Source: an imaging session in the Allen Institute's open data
# When the picture stands still, many interneurons in visual cortex grow more active

Show a running mouse a pattern of stripes and leave it there. One might expect its visual cortex to respond and then settle. In this mouse, more than a quarter of the inhibitory neurons did the reverse. They were quietest three to four seconds after a new pattern appeared, then grew more active until it was about twelve seconds old, while nothing happened on the screen. The next pattern knocked them down again. They traced this sawtooth for most of an hour, long after the mouse had stopped working for its rewards.

Two other surprises point the same way. Interneurons responded more when horizontal stripes returned than when a shifted version took their place. And they were most active of all on the one occasion when the pattern was removed. Much of this inhibitory network behaves as though a fresh, strong image holds it down, and lets go as the image grows stale. That reading is a hypothesis, and the measurements for and against it follow.

## The circuit and the experiment

Inhibition in primary visual cortex comes from several families of cells. Parvalbumin (PV) cells inhibit the cell bodies of excitatory neurons, and somatostatin (SST) cells inhibit their dendrites. Cells that make vasoactive intestinal peptide (VIP) mainly inhibit SST cells, which inhibit them back. Layer 1, at the surface, has interneurons of its own. Because these cells inhibit each other, more interneuron activity need not mean more inhibition of excitatory cells.

In this 19-week-old male mouse, inhibitory neurons of all families carried the calcium indicator jGCaMP8s, so a cell's family can only be guessed. The Allen Institute imaged eight planes, 32 to 330 µm deep, about 11 times a second. This account rests on 424 cell bodies, none of which appeared to be duplicated across planes. Activity is given as percent change in fluorescence (ΔF/F), and differences as percentage points. Shading in the figures is the standard error across trials.

The mouse was at an early stage of learning to lick when a picture changes. A stationary grating stayed on the screen without gaps, and turned by 90° at irregular intervals, 332 times in all. Each grating was held for 7 to 51 seconds, typically 9. There were four versions. The images themselves were not available, but I take 0° and 180° to be vertical, 90° and 270° to be horizontal, and the two versions of each to differ in where the light and dark stripes fall.

The mouse worked only briefly. In the first 11 minutes it answered 27 of 28 changes, though with many premature licks. After a pause and one more burst of effort, it answered just 7 of 250 from minute 16 onward. (Another 26 changes, 20 of them in this late period, came with free water.) Yet it ran for 80% of the session. This left 220 "quiet" changes, without water or early licking, in which a usually active animal simply watched. Most numbers below come from these.

## 1. Some interneurons climb while others fade

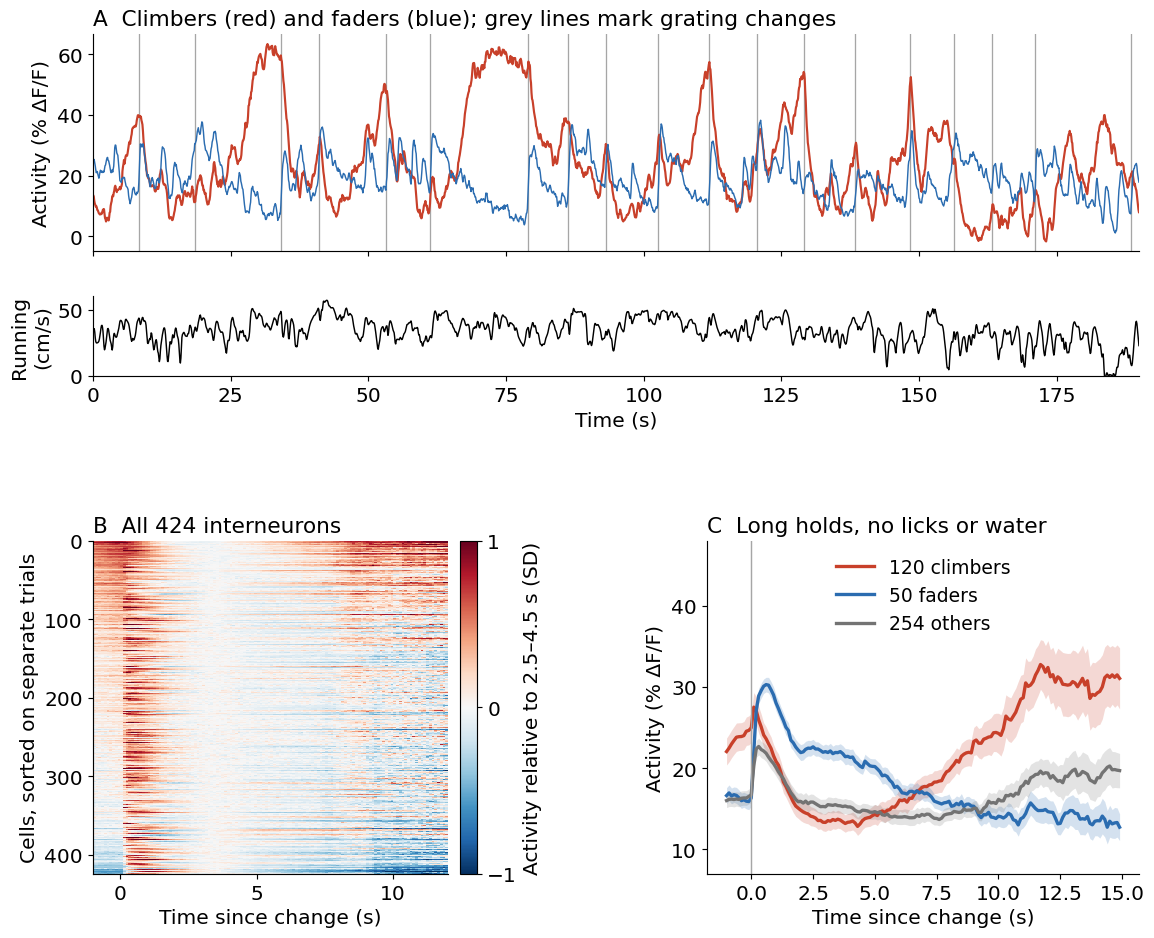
Across 81 quiet holds longer than nine seconds, 120 cells (28%) were reliably more active in the last second than they had been 2.5 to 4.5 seconds after the change. These "climbers" rose on average from 13% to 28% ΔF/F, and levelled off about 12 seconds after the change. Another 50 cells (12%), the "faders", fell from 22% to 13%. The two groups are the ends of a continuum: with all 154 long holds counted, quiet or not, a rise was detectable in 45% of cells and a fall in 16%.

Each cell's habit was stable. In the 73 long holds that played no part in choosing the cells, all 120 climbers rose on average and 49 of the 50 faders fell. Sliding the recording out of register with the stimulus almost never produced climbers in 300 tries. The surrounding mesh of fibres, the neuropil, brightened only about 15% as much as the climbers did, and it brightened around the faders too, even as they dimmed.

The population therefore carries a rough signal of how old the picture is. After minute 16, in stretches set aside for testing, its activity explained 49% of the variance in time since the last change, over the range 2.5 to 16 seconds. Running explained none.

Other work suggests a mechanism. During ten seconds of a drifting grating, VIP and PV cells tend to grow more active while most SST cells decline (Nature Communications, 2022; PMC8873261). If the faders include SST cells, their decline could release the climbers. The climb here is strikingly late, however: it barely starts until the picture is five seconds old.

## 2. A new image resets the climb, and running favours it

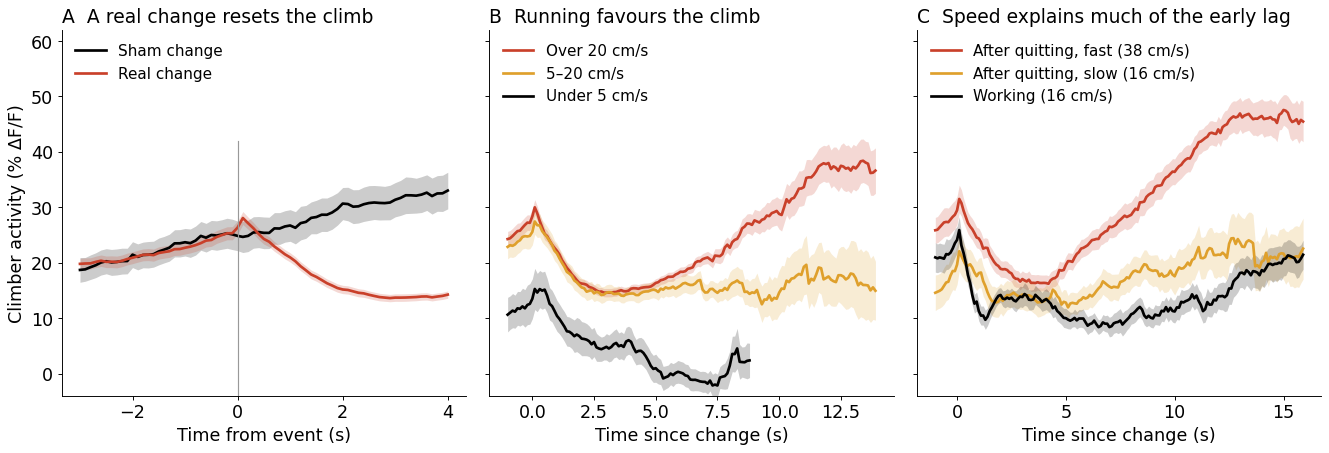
A real change lowered the climbers by 10 points within two to four seconds. After holds longer than 12 seconds, it took them from 39% to 17% in three seconds. On 29 quiet sham changes, when the task scheduled a change but left the picture alone, they rose a further 7 points.

The climb is not a by-product of speeding up. The mouse averaged 24 cm/s both early and late in the long holds, and in 31 holds with steady running the climbers still gained 18 points. But fast running did favour it. In holds of seven to nine seconds, climbers gained 6.5 points when the mouse ran faster than 20 cm/s (89 holds) and lost 5 points when it was nearly still (17 holds). The other cells sank about as much at rest, perhaps because the mouse had often only just stopped. Long holds at rest were too rare to tell whether rest abolishes the climb or only delays it. Running also raised activity generally, in 81% of all cells.

A rising signal before a rewarded event looks like anticipation, and VIP cells do ramp up between familiar images at later stages of this task (eLife, 2020; PMC7043888). Anticipation of water fits poorly here, because the climb flourished while the mouse ignored the changes. An expectation of the change itself is not excluded, since changes never came before about seven seconds, just as the climb gathered pace.

The climb even lagged while the mouse was working. Nine to eleven seconds into a hold, climbers stood at 11% in the first 11 minutes and at 28% after minute 16. Much of that gap goes with speed. The working mouse averaged 16 cm/s in these holds, against 29 later, and later holds at the slower pace reached only 19%. With speed allowed for, the gap shrank to an uncertain 6 ± 3.5 points, so an effect of engagement itself is not established.

One simple mechanism would need two inputs. Running or arousal would supply a steady excitatory drive, and a fresh image a suppression that wears off. With little drive, there would be little for the waning suppression to uncover.

## 3. The first burst ignores what the mouse does about it

Before any of this slow behaviour, each change set off a brief burst, which began within a tenth of a second. It raised activity in 312 cells (74%), while about a tenth of cells fell instead. Even with the entire neuropil signal subtracted, a deliberately harsh test, 216 cells kept their burst.

The burst and the climb tended to belong to different cells. Across the population their sizes were inversely related (rank correlation −0.49, measured on separate trials). All but one of the faders burst, against about half of the climbers.

In the responsive cells, the first third of a second of the burst measured 6.7 points on the 44 changes the mouse answered and 6.6 points on 166 it ignored while running at a similar speed. It was 3.4 points on 19 changes at rest. It did not wear out, measuring 6.0, 6.4 and 6.4 points in successive thirds of the hour. When this mouse quit, its interneurons went on registering changes as strongly as before. The burst probably reflects feedforward excitation scaled by running, and the failure to respond probably arose elsewhere.

## 4. Interneurons hold on to where the stripes are

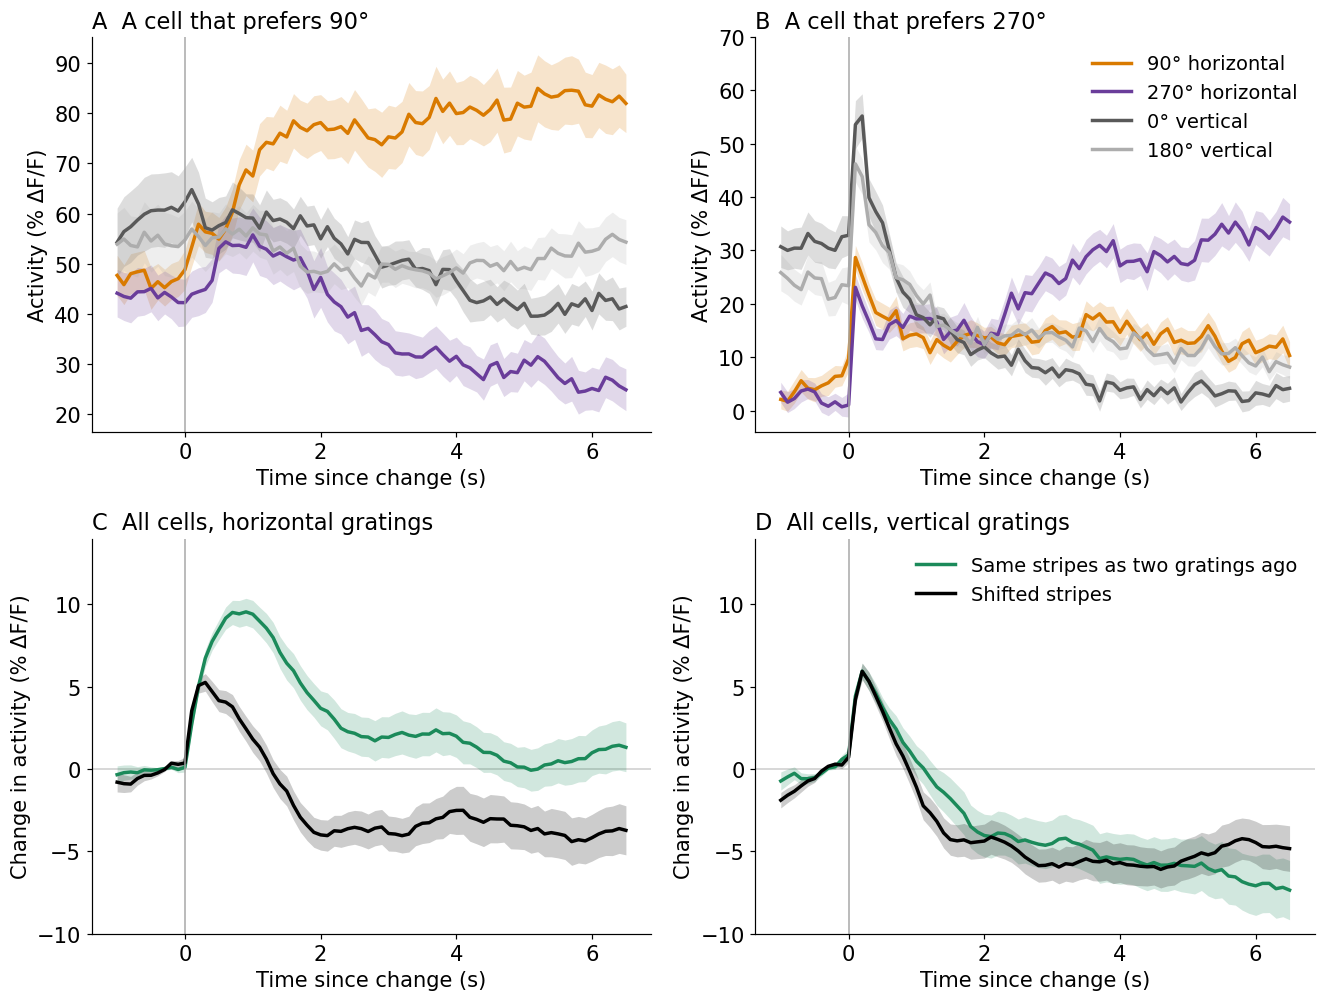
Interneurons are often described as broadly tuned, yet a stationary grating left a detailed and lasting pattern among them. Between 2 and 6.5 seconds after a change, with running accounted for, 66% of cells distinguished horizontal from vertical. More unexpectedly, 71% distinguished the two horizontal gratings from each other; panels A and B show two strong examples. Only 28% distinguished the two vertical ones.

The differences were mostly small, a median of about a quarter of a cell's standard deviation for the horizontal pair. Together they were decisive. On trials set aside for testing, the population identified which of the four gratings was present 95% of the time, six seconds after it appeared. It did equally well at the end of holds longer than 12 seconds.

Of the 299 cells that separated the horizontal gratings, 237 preferred the 90° version. Such a shared bias is expected if this small patch of cortex looks at a small part of the screen, covered mostly by a light stripe in one version and a dark stripe in the other. Stray screen light is a poor explanation, because the remaining 62 cells had the opposite preference and the differences built up over seconds.

## 5. A returning grating evokes more activity than a shifted one

Because horizontal and vertical alternated, each grating was either an exact return of the one seen two steps earlier or its shifted twin. At least 6.8 seconds of the other orientation always lay between. The interneurons still told the two cases apart (panels C and D above).

Between 0.8 and 2 seconds after a horizontal grating appeared, average activity was 7.3 points above its starting level if the grating was a return. It was 0.5 points below if the stripes had shifted (52 trials each). This difference is as large as the burst itself. It survived allowing for running, grating identity and time in the session, and it appeared again, at 4.8 points, in 61 separate trials with licking or water. It measured 8.9 points when the intervening grating lasted under ten seconds, and an uncertain 4.1 ± 2.3 when it lasted longer.

With both orientations pooled, 213 cells were reliably more active for a return and only 6 were less active. The first fifth of a second was unaffected, so the memory acts on what follows the initial rise. Climbers and faders showed it about equally.

Simple fatigue of the interneurons predicts the opposite sign. Adaptation further upstream could give this sign, if a strong image suppresses them. A long look at stripes should leave an imprint in the retina or thalamus. The same stripes, falling on that imprint, would be effectively weaker and suppress less. Shifted stripes would be effectively stronger and suppress more.

Vertical gratings left a much weaker memory. It was 1.7 ± 1.1 points on quiet changes, significantly less than for horizontal ones (p = 0.0003), and became detectable only with all changes counted (2.3 ± 0.9). They also gave weaker coding of stripe position and a smaller climb, 10 points against 19. One guess covers all three. Head-fixed mice move their eyes almost entirely sideways (eLife, 2021; PMC8747496). Such movements would refresh vertical stripes on the retina while leaving horizontal stripes in place. Eye position was not available to test this.

## 6. The top of the cortex keeps a different time

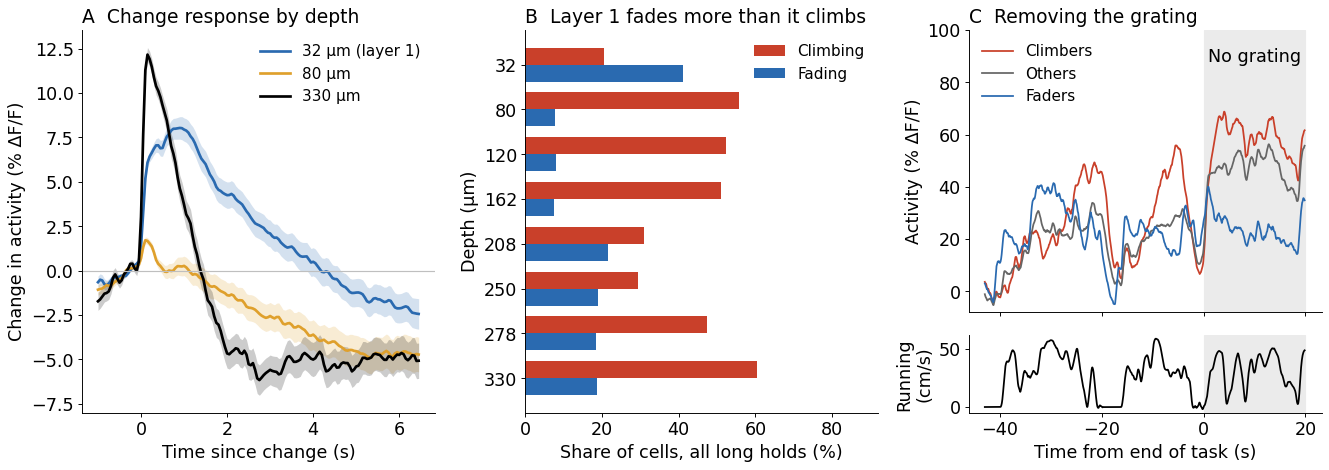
The plane at 32 µm, in layer 1, was the only one where more cells faded than climbed. Across all 154 long holds, 14 of its 34 cells faded (41%) and 7 climbed (21%), too weakly or erratically to stand out on the quiet holds alone. In the planes below, 14% faded and 47% climbed. The layer 1 response to a change was drawn out: after a quick initial rise, it peaked at 0.8 seconds and had halved by 2.3 seconds. At 330 µm it peaked at 0.2 seconds and had halved by 1.0. The layer 1 cells were also the least tied to running, with a median correlation of 0.04, compared with roughly 0.1 to 0.3 in the deeper planes.

Below the top plane the burst grew with depth. Averaged over all cells it was 1.4 points at 80 µm, about 5.5 at 250 to 278 µm, and 10.8 at 330 µm. Climbing followed no such gradient. It was found in half or more of the cells both at 80 to 162 µm and in the deepest plane.

The large, fast response at depth probably reflects PV cells close to the thalamic input in layer 4. Layer 1 interneurons are known to produce prolonged inhibition of distal dendrites (Neuron, 2018; PMC6226614), and their slow response here would suit that job. Slower clearance of calcium could contribute, and each depth is represented by a single field of view.

## 7. Removing the grating was followed by the most activity

When the task ended, imaging continued for 20 seconds without a grating, presumably on a blank screen. The mouse, which had paused, began running again, and average activity jumped to 48% ΔF/F and stayed high. Recently changed gratings in the preceding ten minutes had given 18% at a similar running speed. No equally long stretch of the task exceeded 36%.

Climbers went from 18% to 59%, while faders hardly moved (25% to 23%). The more a cell climbed during a held grating, the more it tended to gain without one (rank correlation 0.38). An ageing picture may thus move the network part of the way toward its no-picture state. This fits the finding that VIP cells prefer weak stimuli and are suppressed by high contrast, opposite to SST cells (eLife, 2020; PMC7591255).

The resemblance has limits. Cells that neither climbed nor faded also surged, from 17% to 47%. The pattern of which cells fluctuated together without a grating matched the pattern under gratings only weakly (correlation 0.24, against 0.36 to 0.54 for equally short samples with a grating). And the 20 seconds before the task, when the mouse moved slowly, gave only 15%, little above the 12% under the early gratings, and did not clearly single out the climbers. The final surge is a single event. It may include a rebound from an hour of stripes, a change in screen brightness, or surprise.

## What this adds up to

This one session shows inhibitory neurons working on several time scales. A burst marks each change within a fraction of a second. Over the next seconds, activity depends on where the stripes lie and on what lay there before. Over ten seconds, the balance passes from one set of interneurons to another, at least while the animal runs.

My guess is that slow adaptation of the visual input weakens a suppressive pathway, perhaps through SST cells, and uncovers a running-related drive to other interneurons. If those include VIP cells, cortex would turn up its gain while the scene is unchanging and turn it down when something new arrives. Three facts urge caution. Climbers are numerous and common at depth, so they are unlikely all to be VIP cells. The image never fades entirely, since its identity stays readable throughout. And the return effect is no larger in climbers than in other cells, so it may have a separate cause.

Changes over the hour also need care. Of 17 cells that lost much of their activity after the opening minutes, and so seemed to track the mouse's motivation, most lay at the upper or lower edge of the image. They probably drifted out of view, and all 81 cells in those margins were left out of this account. Excitatory cells and pupil size were not measured here, so what the climb does to the output of cortex remains unknown.

